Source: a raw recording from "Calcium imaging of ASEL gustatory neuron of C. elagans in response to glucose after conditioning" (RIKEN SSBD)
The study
Adult worms are kept overnight on NaCl-free plates with 100 mM glucose (conditioned) or without glucose (naive), then held in a microfluidic device while glucose at the nose is stepped down and back up. The groups are naive wild type, conditioned wild type and conditioned unc-13(e51), a mutant defective in synaptic transmission.

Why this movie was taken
It is one of several recordings of single naive wild-type worms, the control group. The head is filmed, with the FRET calcium indicator YC2.60 in ASEL. Three panels show the same field: CFP (left), YFP (middle), and YFP/CFP ratio (right; blue 1.4 or less to red 2.8 or more, higher with more calcium, brightness following total fluorescence). Ratio colour at dim edges or in autofluorescent tissue is not a calcium readout. 241 frames, about 0.544 s apart, 0 to about 130 s; 0.4 µm per pixel. Glucose is 15 mM at the start, 0 mM from about frame 101 (54 s) and 15 mM again from about frame 201 (109 s); switch frames are inferred from the protocol. Images are background-subtracted and smoothed, with no motion, bleaching or bleed-through correction, so movement and focus also change brightness.

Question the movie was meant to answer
Does the ASEL calcium signal in a naive worm change when glucose is removed or returned, and if so, when and in which direction?

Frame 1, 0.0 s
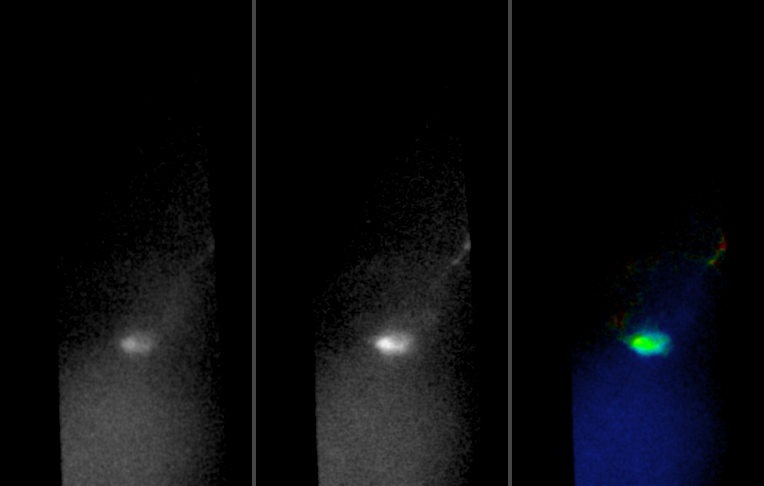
ASEL, the left member of the ASE pair of taste neurons, has a mid-range calcium level in 15 mM glucose. Its compact cell body has a YFP/CFP ratio of roughly 2.1, and one frame cannot say whether that is rest or the tail of earlier activity. The lower ratio around its margin probably reflects dilution by surrounding tissue light rather than a calcium gradient. The faint process ahead of it, best seen in YFP, is probably part of the dendrite running toward the nose, but it is too dim for its ratio to be trusted. The broad low-ratio haze is body tissue, not neuronal calcium.

From other work, ASEL's ciliated dendritic ending samples the outside at the nose. Salt increases excite it through receptor guanylyl cyclases, cGMP and TAX-2/TAX-4 channels, and the depolarisation then opens the L-type calcium channel EGL-19 (PMC6401061). Its axon signals to interneurons in the nerve ring. In YC2.60, calcium-bound calmodulin grips the M13 peptide and brings CFP and YFP together, so YFP rises as CFP falls.

The experiment asks whether this neuron also reports glucose steps in a worm not conditioned with glucose. A response could arise in ASEL itself or come from other neurons. One frame gives only the baseline, so whether it is steady remains to be seen.

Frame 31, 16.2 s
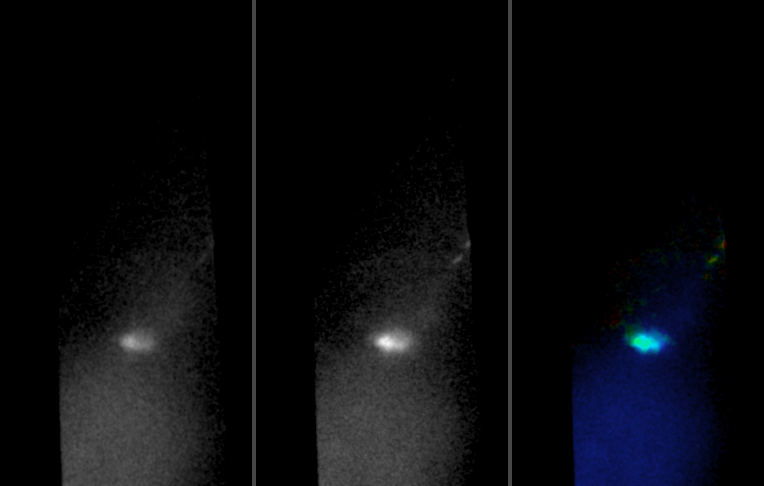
ASEL's calcium level wanders while the glucose around the worm should still be 15 mM, so this baseline is not flat. The cell-body ratio falls from about 2.1 to 1.8 by 5.4 to 6.0 s, is back near its starting value by 8.7 to 10.3 s, then falls again by 13.5 s and is still low at 16.2 s. Because it dips, recovers and dips again over seconds, bleaching alone cannot explain it. The surrounding tissue lies below the bottom of the ratio scale, so its unchanging look proves little; its own YFP and CFP show only a slow upward drift, which cannot make a dip.

The fluctuation probably reflects small changes in membrane potential and calcium entry, balanced by pumps that clear calcium, or changing input from other neurons. The soma also shifts slightly, however, so focus and the share of tissue light mixed into its signal could contribute. Any response to glucose removal must therefore stand out from swings of about 0.3 ratio units.

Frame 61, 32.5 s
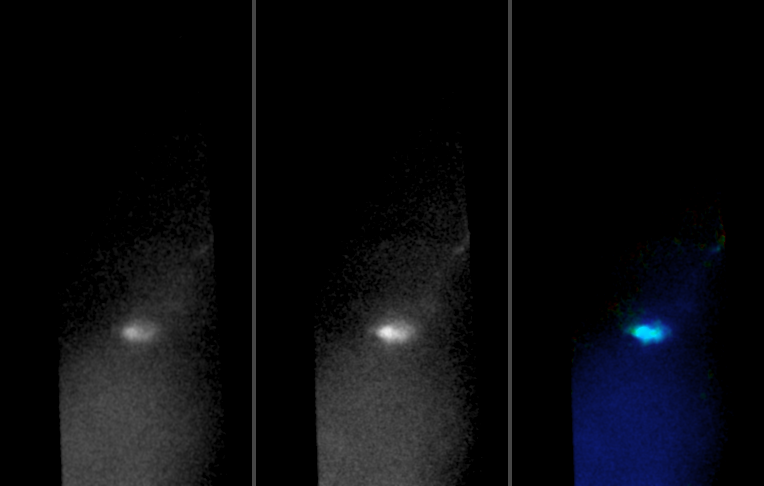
ASEL goes through another calcium swing with no programmed glucose change. The cell-body ratio dips to about 1.75 at 19.0 s, climbs to roughly 2.0 by 22.2 s, stays near 1.9 to 2.0 until 27.1 s, then drops back by 29.8 s and ends near 1.7 at 32.5 s. The soma is low in ratio both when it lies farthest back, at 19.0 s, and when it lies near its farthest forward, at 32.5 s, so position alone does not set the signal, although focus could still contribute.

A likely cause is a brief, weak depolarisation that admits calcium, followed by pumping back out. YC2.60 binds calcium tightly, with a dissociation constant near 0.04 µM in vitro (PMC4243560), so it can reveal small changes near rest. Whether the drive is intrinsic to ASEL or arrives from other neurons cannot be told here. This swing is about as large as the first one, close to 0.3, so a glucose response must be larger, longer or clearly time-locked to the switch.

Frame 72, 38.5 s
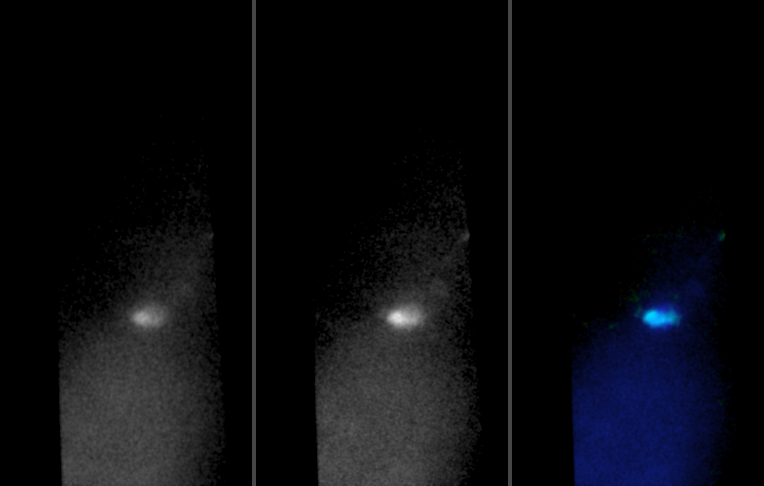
ASEL's calcium settles at its lowest level so far, still before the programmed glucose change, and then holds it. The cell-body ratio slips from about 1.7 at 32.5 s to roughly 1.65 by 33.6 s and stays there to 38.5 s, without the rebound that followed earlier dips. The soma moves toward the nose only after about 36.3 s, when the fall is already over, so this movement does not explain it. YFP and CFP at the soma both ease slightly in the last seconds, as focus shifts, while their ratio stays level.

Calcium entry is probably weaker now, allowing pumps and exchangers to bring the cell to a steady low level, which is the best estimate of ASEL's rest so far. YC2.60 releases calcium slowly, so its signal may trail the true fall. Gradual YFP bleaching or a changing share of tissue light could add to the lower level. A response at 54 s should be judged against the level just before it.

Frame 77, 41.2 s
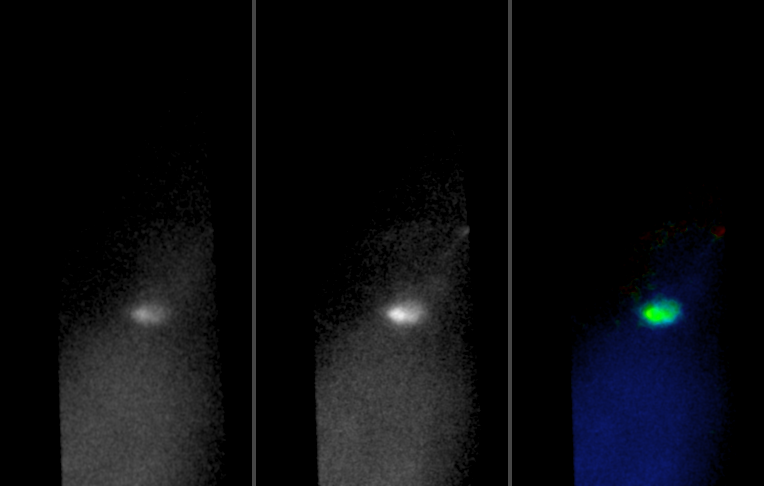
ASEL's calcium rebounds quickly, about 13 s before glucose is due to change. The cell-body ratio climbs frame by frame from about 1.65 to 2.1 in 2.7 s, far faster than the preceding decline. CFP dims at the soma while YFP holds or brightens slightly, the opposite changes expected when calcium binding increases FRET. The soma barely moves and the tissue ratio stays low, so focus alone is an unlikely cause.

ASEL has probably depolarised, opening voltage-gated calcium channels faster than pumps can clear the calcium that enters. The faint process toward the nose also loses CFP while its YFP remains visible, hinting that calcium rises there too, but it is too dim to show where the signal began. Spontaneous activity and synaptic input both remain possible.

This recovery argues against YFP bleaching as the main cause of the last decline. Spontaneous swings now reach about 0.45, so size alone cannot identify a glucose response.

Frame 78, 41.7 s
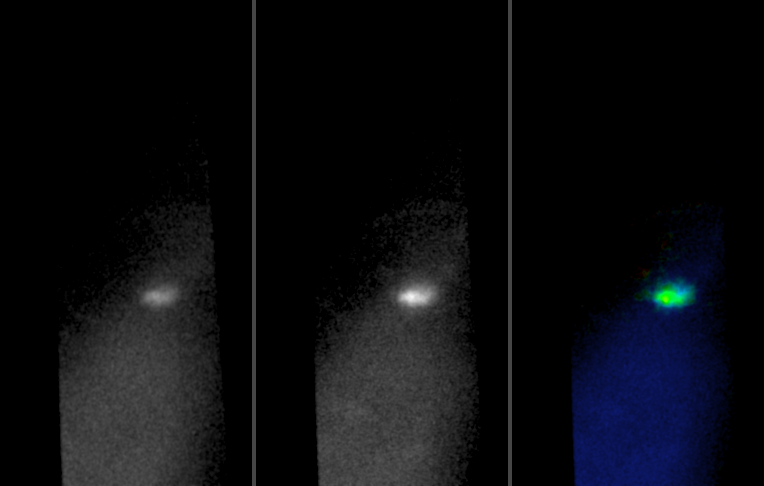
ASEL's calcium stays raised while the worm's head makes a quick move. In about half a second the soma travels roughly half its own length, mostly toward the nose, and the surrounding tissue edge shifts with it, so body-wall muscles have probably moved the whole head inside the device. The cell-body ratio nevertheless remains about 2.1, suggesting that calcium entry and removal are now near balance, or that YC2.60's slow calcium release is holding the signal up.

The soma's rear still reads slightly above its front, as it did before the jump, but uneven tissue light could do this, so it is not good evidence for a calcium gradient. The process is no longer distinct after the move, so whether its own calcium stays up cannot be followed. Glucose should still be 15 mM; the rise preceded this jump, so the jump cannot have caused it.

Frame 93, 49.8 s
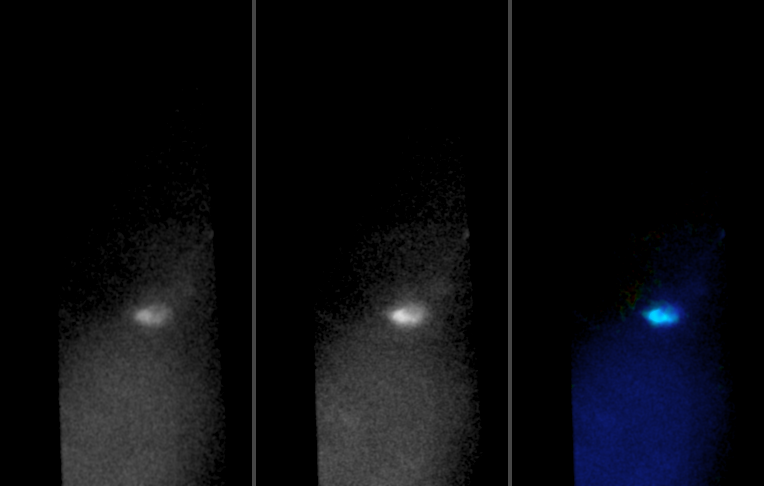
ASEL's calcium transient decays, returning the cell almost to its pre-transient low before glucose is due to be removed. The cell-body ratio starts to ease straight after its peak, passing 1.95 at 43.3 s and 1.8 at 44.4 to 45.5 s, reaches about 1.7 by 46.6 s, and then sits at 1.65 to 1.7 to 49.8 s. CFP brightens at the soma while YFP changes little, the pattern expected when YC2.60 releases calcium. The head slips back, then forward and back again, but the ratio follows a smooth fall and a flat floor, so movement cannot account for the decline.

The neuron has probably repolarised, closing its calcium channels so that pumps and exchangers outpace entry. The fall takes about 5 s against 2.7 s for the rise, as expected for fast entry and slower clearance, although slow release by YC2.60 may stretch it.

With glucose due to change at about 54 s, the local baseline is low and close to level. A rise soon afterward could therefore be either a response or another spontaneous transient.

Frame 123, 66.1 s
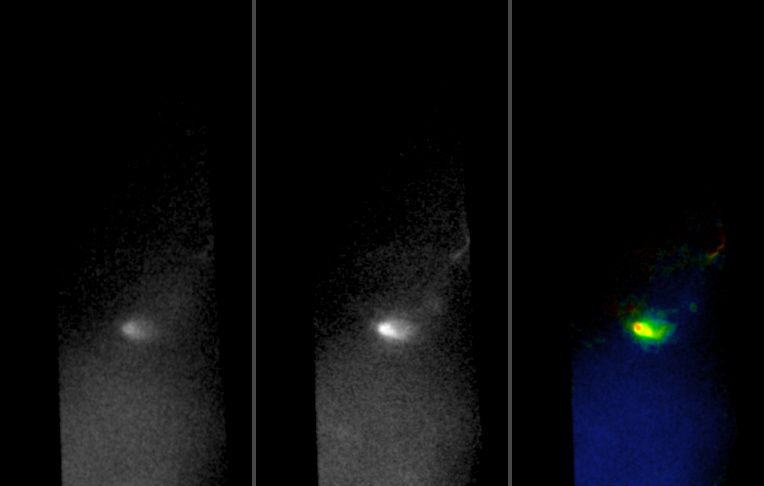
ASEL's calcium climbs strongly within about a second of the inferred glucose removal, making this the first good candidate for a stimulus response. The cell-body ratio is flat at about 1.65 through 54.2 s, jumps to nearly 2.0 by 54.7 s and 2.15 by 55.2 s, passes 2.5 by 57 s, and holds a high of about 2.6 to 2.65 from 57.4 to 62.8 s before easing to 2.4 at 66.1 s. This exceeds the spontaneous peaks of about 2.1 and lasts longer. CFP dims by about a quarter while YFP brightens by about a fifth with the soma moving little, so this is a true calcium rise. The head's backward shift at the end follows it.

Glucose removal has probably depolarised ASEL, with continuing calcium entry nearly matching clearance, though slow YC2.60 release may prolong the signal. The process near the field edge changes from a low to a high ratio within the first second too, its CFP dimming as its YFP brightens, so calcium probably rises along it as well; it is too faint to show which part led. ASEL might sense the change itself or receive input from other neurons; an osmotic effect is also possible if the solutions were not balanced. Because the switch time is inferred and this is one trial, a coincidental spontaneous transient is unlikely but not excluded. Uneven ratios within the soma need not mean a calcium gradient.

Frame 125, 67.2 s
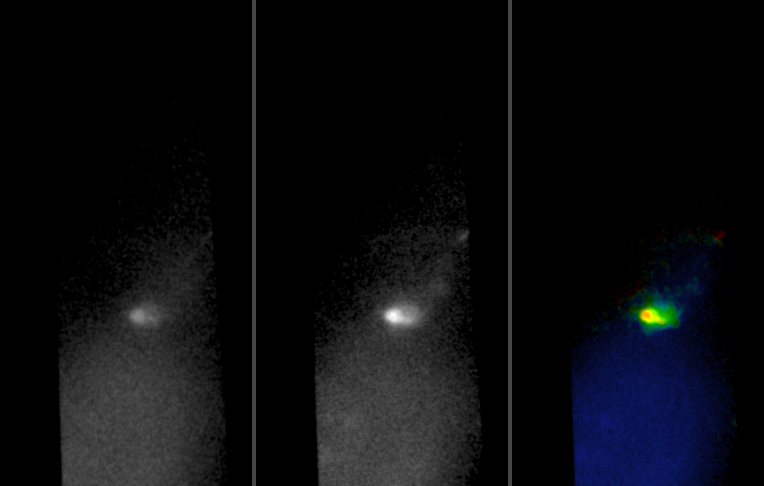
ASEL keeps its calcium high about 13 s after the inferred glucose removal, while the head moves back toward the nose. The soma travels a little under half its length in 1.1 s, yet its brightest part still reads about 2.4 to 2.5, with no clear rise or fall. CFP and YFP dim slightly together, pointing to a focus change rather than YC2.60 binding or releasing calcium. The faint process near the edge shifts forward too, so body-wall muscle is probably moving the whole head.

By this long after its rise, the transient near 41 s had already decayed almost to its starting level. The present plateau therefore favours continuing calcium entry over slow indicator release alone, though one trial cannot prove that glucose removal drives it. The highest ratio stays in the rear of the soma, where YFP is also brightest; less dilution by tissue light could explain this without a calcium gradient.

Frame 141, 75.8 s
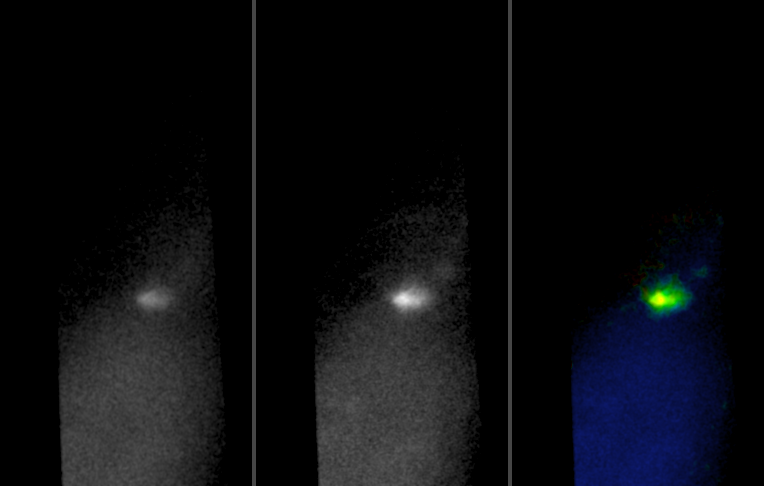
ASEL's calcium keeps coming down while glucose should still be absent, then turns up again, and stays well above its level before the switch. The cell-body ratio is about 2.4 at 67 to 69 s, eases to roughly 2.2 by 74.2 s, and rises to about 2.35 by 75.8 s. Most of the fall happens while the soma hardly moves, so a focus change is unlikely to explain it. The upturn comes with a forward shift of the head, during which both channels dim but CFP dims more, so movement may add to it without clearly accounting for all of it.

Calcium entry has probably weakened without stopping, letting clearance gain slightly. Inactivating calcium channels, adaptation in the sensory pathway or fading input from other neurons could each do this. If glucose removal drove the rise, the response is strongest early and then partly relaxes, rather than holding steady. A prolonged spontaneous transient remains possible, although the ratio never drops closer than about 0.5 to the pre-switch level in the 22 s after the inferred switch.

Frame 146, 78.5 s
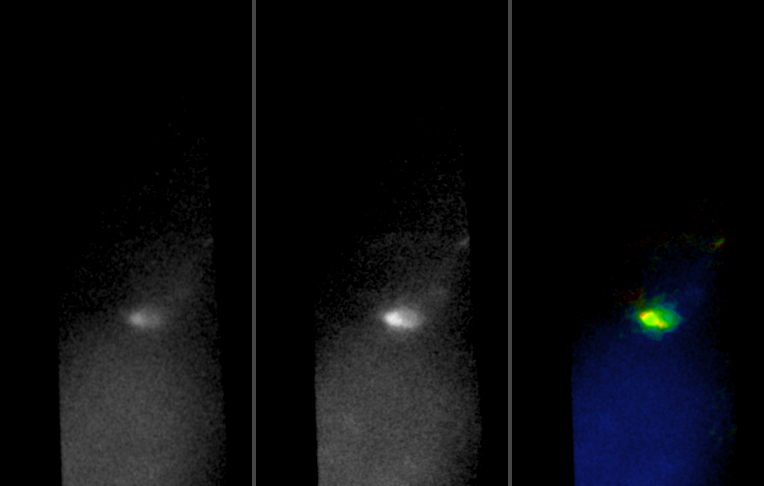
ASEL's calcium makes a small secondary rise some 22 to 24 s after the inferred glucose removal, interrupting its relaxation. The cell-body ratio goes on up from about 2.35 to 2.45 by 77.5 to 78.0 s, then returns to roughly 2.3 by 78.5 s. The soma lies almost where it was at 75.8 s when the ratio peaks, and the ratio is still high at 78.0 s after the head has drawn partly back, so position alone does not explain the rise. Calcium entry probably strengthened briefly and then fell back toward balance with clearance, a fluctuation of about the size seen before the switch, though a focus change could contribute.

The head draws back, away from the nose, probably by body-wall muscle contraction. The highest ratio sits at the soma's rear margin at 77.5 and 78.0 s, but slight channel mismatch there could mimic a gradient. A short process segment, possibly dendrite, becomes visible farther toward the nose as the head retracts; its brief high ratio is too dim to show dendritic calcium.

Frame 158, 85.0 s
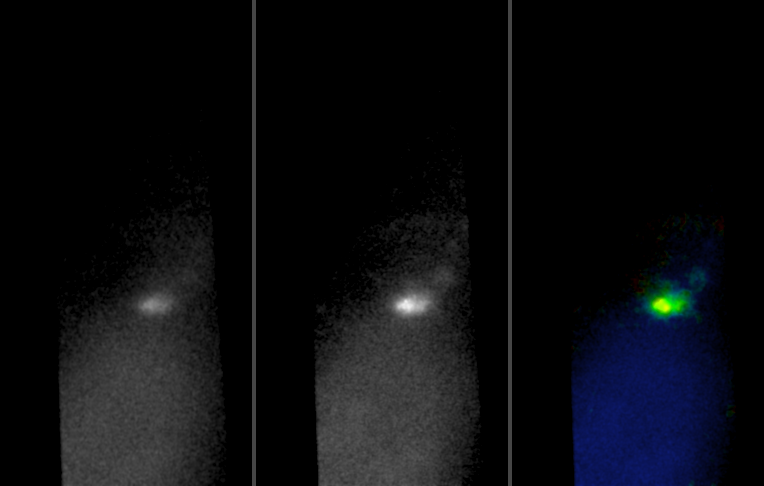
ASEL's calcium stays raised about 31 s after the inferred glucose removal, with a shallow sag and partial recovery rather than a return to rest. The brightest part of the soma slips from a ratio of about 2.4 to roughly 2.2 by 81.8 to 82.9 s, then reads about 2.3 at 85.0 s, still some 0.5 to 0.6 above the pre-switch level. Weak continuing calcium entry is probably still opposing clearance, while entry has eased since the early peak, consistent with partial adaptation of a sustained response.

The sag itself is uncertain. The head draws back until about 82.9 s and then moves toward the nose as the ratio recovers, so changing focus and tissue light could account for a swing this small. The process segment toward the nose is clearer during retraction and fades on the forward move, while a faint patch shows just ahead of the soma; neither is bright enough to report dendritic calcium.

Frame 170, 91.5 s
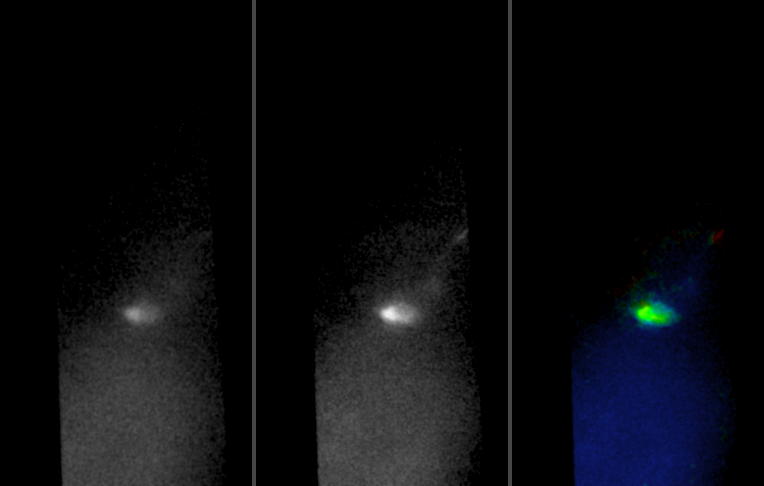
ASEL's calcium continues to relax while glucose should still be absent, but about 37 s after the inferred removal it has not returned to its pre-switch level. The brightest part of the soma holds a ratio near 2.3 to 2.4 until about 87 s, then slips to roughly 2.15 by 90.5 s and stays near 2.2 at 91.5 s. The head draws back mainly before 87.2 s, whereas most of the ratio fall comes later with the soma nearly still, and CFP brightens at the soma while YFP changes little. Both points favour calcium loss from YC2.60 over movement alone, although focus could contribute.

Clearance is probably gaining on a weakening calcium entry, as partial adaptation would predict. The remaining elevation, about 0.4 to 0.5, is now no larger than the spontaneous swings, so its persistence is the stronger evidence for a response. The process toward the nose reappears, but its high ratio at the field edge is too dim to show dendritic calcium.

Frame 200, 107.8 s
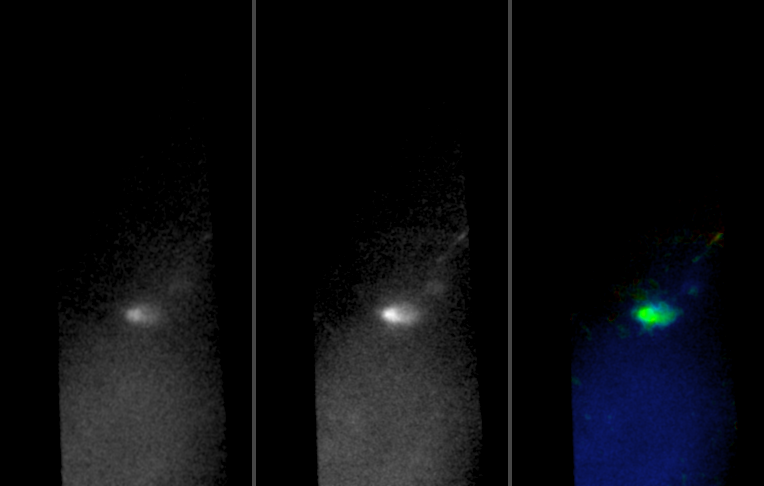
ASEL's calcium stays above the pre-switch level right up to the end of the glucose-free period, while still slowly relaxing. The brightest part of the soma rebounds to a ratio of about 2.35 to 2.4 at 92.6 to 93.2 s, is back near 2.15 by 97 s, holds about 2.1 to 2.15 until 105 s, then sags to roughly 1.95 to 2.05 at 107.3 to 107.8 s. The rebound starts with the soma nearly still, so a brief strengthening of calcium entry is likely, although a small forward shift follows and focus may add to its top.

A small, sustained calcium entry probably still opposes clearance, as expected if glucose removal produces an early peak followed by partial adaptation; about 0.3 to 0.4 of the original rise of about 1.0 is left. A lasting shift in ASEL's spontaneous activity could look similar. Glucose should return at about 109 s; a response must now depart from a level near 2.0 to 2.1 faster than this slow sag. The process toward the nose is clearer in YFP, but still too dim to report dendritic calcium.

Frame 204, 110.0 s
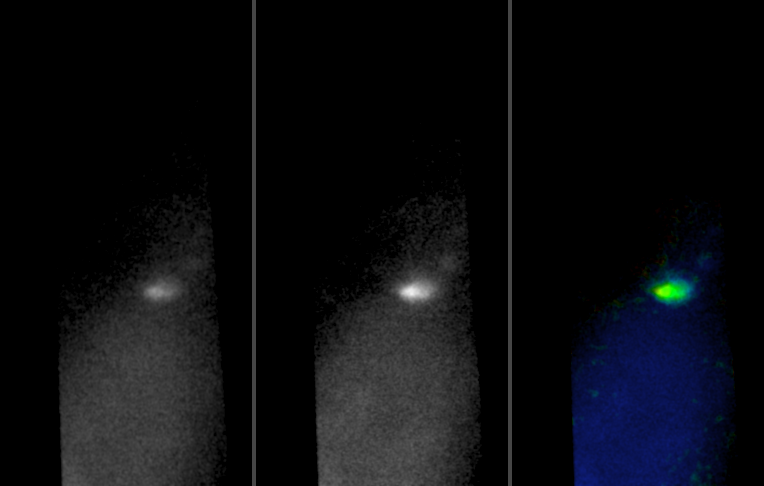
ASEL's calcium ticks upward just as glucose is about to return, so this small rise is not clearly a response to it. The cell-body ratio goes from a low of about 1.95 at 107.3 s to 2.05 at 107.8 s and roughly 2.25 by 108.3 s, then stays near 2.2 through 110.0 s. CFP dims while YFP holds up and the soma moves little until 108.9 s, which favours calcium binding to YC2.60 over a movement effect. A brief strengthening of calcium entry is probable, but the change is within ASEL's spontaneous range and starts a frame or two before the inferred switch. A slightly mistimed switch could still put the two together.

The head then moves toward the nose by most of a soma length, mainly after 108.9 s, probably through body-wall muscle contraction, and the process drops from view. The high-ratio spot at the front of the soma at 108.9 s lasts one frame and is no evidence of a calcium hotspot. No clear fall in calcium has yet followed glucose return, though only about a second has passed.

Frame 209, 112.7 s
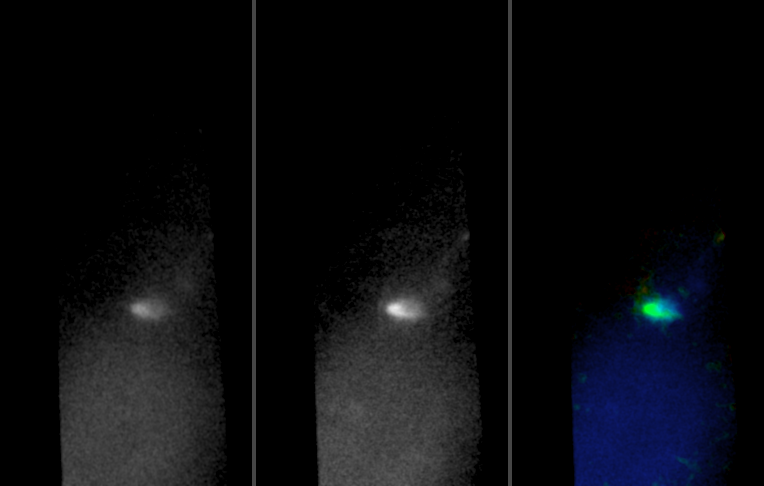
ASEL's calcium starts to fall within about 2 s of the inferred glucose return, the direction expected if removal had excited the cell. The cell-body ratio slides without a pause from about 2.2 at 110.0 s through 2.1 at 110.5 to 111.0 s to roughly 2.0 at 112.7 s, just below the late glucose-free level. The fall to 111.6 s occurs with the soma almost still. CFP ends slightly brighter and YFP slightly dimmer, favouring calcium release from YC2.60. The head then draws back, so focus may add to the later fall, especially at the dimmer front of the soma.

Restored glucose has probably reduced the drive on ASEL, directly or through other neurons, letting pumps outpace calcium entry. The fall is still within the spontaneous range and partly undoes the uptick before the switch, so it must continue toward 1.7 to count as a clear off-response. The spot on the process near the field edge is too dim to report calcium.

